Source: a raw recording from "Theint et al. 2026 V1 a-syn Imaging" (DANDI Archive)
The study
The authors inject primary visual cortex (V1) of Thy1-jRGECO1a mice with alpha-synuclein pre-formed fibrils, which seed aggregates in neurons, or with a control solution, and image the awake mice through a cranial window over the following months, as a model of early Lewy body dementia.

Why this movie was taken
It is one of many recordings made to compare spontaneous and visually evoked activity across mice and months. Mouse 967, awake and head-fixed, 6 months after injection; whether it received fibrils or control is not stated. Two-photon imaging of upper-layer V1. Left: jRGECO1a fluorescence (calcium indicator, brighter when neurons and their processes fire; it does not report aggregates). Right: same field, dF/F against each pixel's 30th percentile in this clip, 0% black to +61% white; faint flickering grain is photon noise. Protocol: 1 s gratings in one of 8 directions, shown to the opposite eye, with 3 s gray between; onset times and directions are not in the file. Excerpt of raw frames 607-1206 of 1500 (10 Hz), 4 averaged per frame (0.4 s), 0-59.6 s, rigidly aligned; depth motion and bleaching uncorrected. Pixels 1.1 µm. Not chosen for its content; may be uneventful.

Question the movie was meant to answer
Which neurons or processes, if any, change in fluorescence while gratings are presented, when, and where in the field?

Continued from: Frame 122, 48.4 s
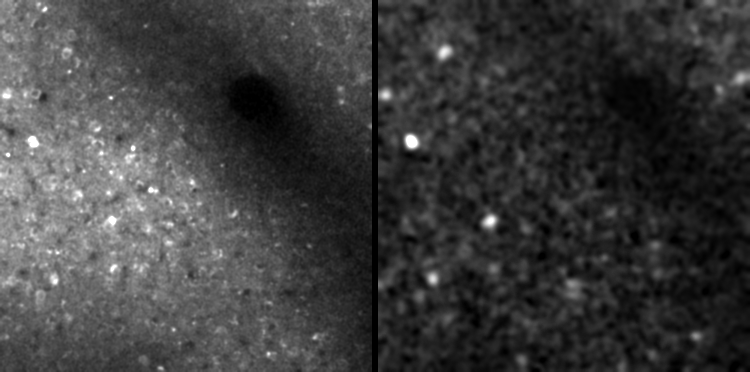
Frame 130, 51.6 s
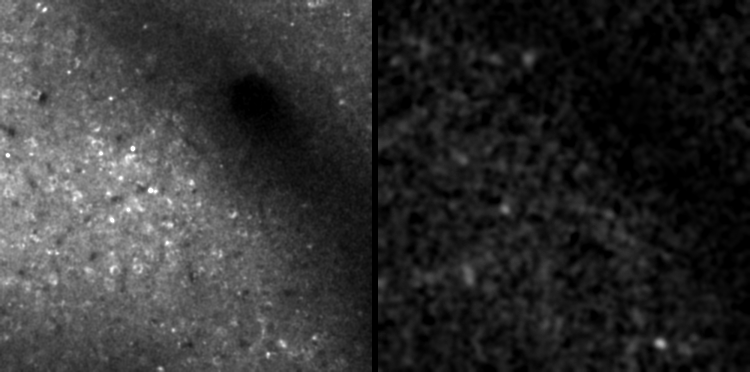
V1 drops from the 48.4 s activation into quiet, with only a few weakly active neurons. Neuropil and most bright somata collapse together by 48.8 s, as fast clearance allows when a brief burst ends across the population. The most intense soma keeps only a trace. One near-side companion probably keeps firing: it remains clear at 48.8 s, is faint at 49.6 s and brightens again at 50.0 s against a dark background. It is lost by 50.4 s.

Two other near-side cells take modest turns. One peaks at 50.0 s and fades, while another builds from 50.0 to 50.4 s and is gone by 51.2 s. A different soma appears at 51.2 s and strengthens slightly at 51.6 s, suggesting continued firing.

Neuropil recovers gradually from 49.6 s, which low-level shared input or slow depth drift could explain. No coordinated burst appears, so any gratings shown here drove few of the visible somata.

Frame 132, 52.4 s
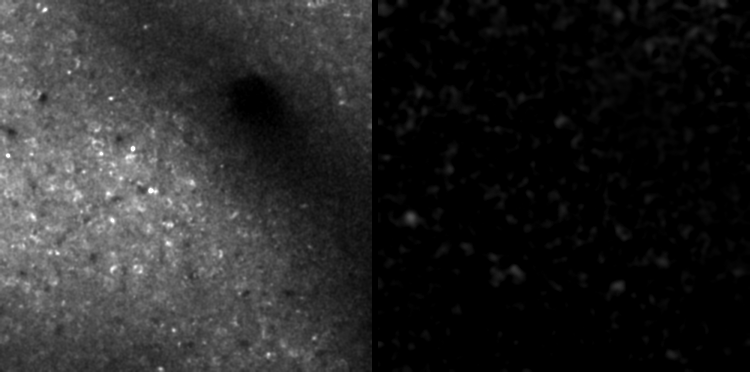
V1 briefly recruits a new, dispersed set of neurons, then falls almost silent. At 52.0 s a cell beyond the vessel brightens with a weaker companion close by, while two neighbouring somata beside the vessel shadow and another close pair on the near side also rise. The background is already darkening, so local calcium entry from short spike bursts explains these signals better than a field-wide rise. Neighbours that rise together may share input, but one frame cannot establish that.

All of these signals are nearly lost by 52.4 s, as expected if each cell fired only briefly, because the indicator clears well within a frame. Near-side neuropil falls with them. Three or four weak spots remain, too faint to count confidently as firing.

The strongest soma at 51.6 s also disappears within one frame, so its firing had probably stopped. No sustained response is evident.

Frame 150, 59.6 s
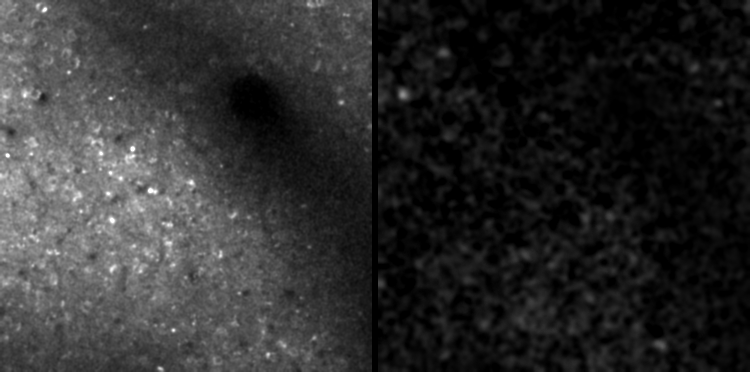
V1 ends the movie in its quiet, sparse mode, with single neurons firing in turn and no coordinated burst. The near-side neuron that fired at 44.4-44.8 s is active again at 52.8 s and weakly at 56.8 s, and a cell beyond the vessel brightens at 53.2 s. Neuropil on the near side rises at 54.8 s and falls by 56.0 s, when one ring-shaped soma far from the vessel shadow brightens strongly against the dark background. It dips, fires again at 56.8 s and is at baseline by 57.2 s, when a cell at the near-side edge fires and then fades to a trace by 58.4 s, as expected for calcium clearance.

Neuropil fluctuates weakly from 57.2 s, from either low-level shared input or slow depth drift. At 59.6 s the 56.0 s soma is weakly raised again beside a brighter new cell.

Across the movie the near-side neuron's bursts, near 0.4, 12.8, 20.8, 24.8, 32.8, 44.4, 52.8 and 56.8 s, keep one phase of a 4 s cycle while skipping other cycles, as a tuned, grating-driven cell would. Dozens of other cells also carry a component at exactly 4 s, so part of the activity is probably evoked. Onset times and directions remain unknown, so tuning cannot be measured, and no fibril effect can be inferred.

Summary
In this patch of V1, spiking admits calcium that brightens jRGECO1a in somata, while the neuropil sums signal from many dendrites and axons. Most neurons stay near baseline and small, changing subsets take turns, as at 0.0 s, when two separated somata stand out. Wider activations come near 5.2, 9.2, 11.2-12.4, 16.4-18.0, 23.2, 43.6 and 48.4 s, and the broadest runs from 30.0 to 34.4 s. Quiet spells such as 40.0 s and most of 45-47.6 s separate them. Most transients rise within one or two frames and lose about 60% of their peak in the next, as expected for this indicator in Thy1 mice (half-decay 110-180 ms; PMC6181368), so signals lasting longer imply repeated spiking. The clearest sustained event is a cell beside the vessel shadow, active from 32.0 to 34.8 s. Neuropil rises across the field by up to about 14% (43.6 s), more when more somata are active. Static spots keep their contrast and capillaries brighten less than neuropil, so this is probably mainly neuropil calcium, although brief movement softens 26.0 and 31.6 s. The movie ends quietly.

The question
The movie answers much of it. Of 260 active sites, 44 carry a strong 4.0 s rhythm, the stimulus period, where about 3 are expected by chance. Nearby periods have few, and this mouse's black-screen recording has 4 of 390. So part of the activity is very probably grating-driven. About 24 of these sites peak 0.4-1.6 s after whole multiples of 4 s in the clip, a window that suits a 1 s grating. Another 17 peak 1.8-3.4 s after and dip in that window, as offset-responsive or grating-suppressed cells would. Which group marks the grating is an inference, as onsets are not recorded. The cells are scattered, mostly on the near side, with a few beyond the vessel. The clearest, a near-side neuron, fires near 0.4, 12.8, 20.8, 24.8, 32.8, 44.4, 52.8 and 56.8 s. Other strong bursts, such as the cell beyond the vessel at 2.8, 13.2, 22.4 and 46.8 s, keep no such phase. Individual processes are not resolved reliably, apart from probable proximal dendrites at 29.6 and 32.0 s. Weak signal under the vessel shadow cannot be read as silence, and no fibril effect can be inferred.

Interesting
1. Neighbouring neurons sometimes fire together but not always. The 30.8 s pair rises together, yet one member fires alone at 33.6-34.0 s, and one of the 44.0 s pair fires alone at 48.4 s. This could mean partly shared input or tuning. Confidence is moderate for the co-activity and low for the cause. Pairwise correlations across all 1500 frames, sorted by grating direction, would test it.

2. Most of the brightest compact spots stay bright at rest throughout with little dF/F. Non-responsive jRGECO1a accumulates in lysosomes, also in these Thy1 lines (PMC4846379, PMC6181368); autofluorescent deposits or filled cells are alternatives. The stability is certain, the identity is not. Spectral imaging, indicator-negative littermates and later histology with lysosomal and phospho-synuclein markers could separate these.

3. The near-side neuron responds in matching cycles 32 s apart, and part of the 5.2 s group returns at 37.2 s. Eight directions at 4 s each would take 32 s, so the order may repeat. Confidence is low, because the population as a whole does not clearly repeat. The stimulus log would settle it.

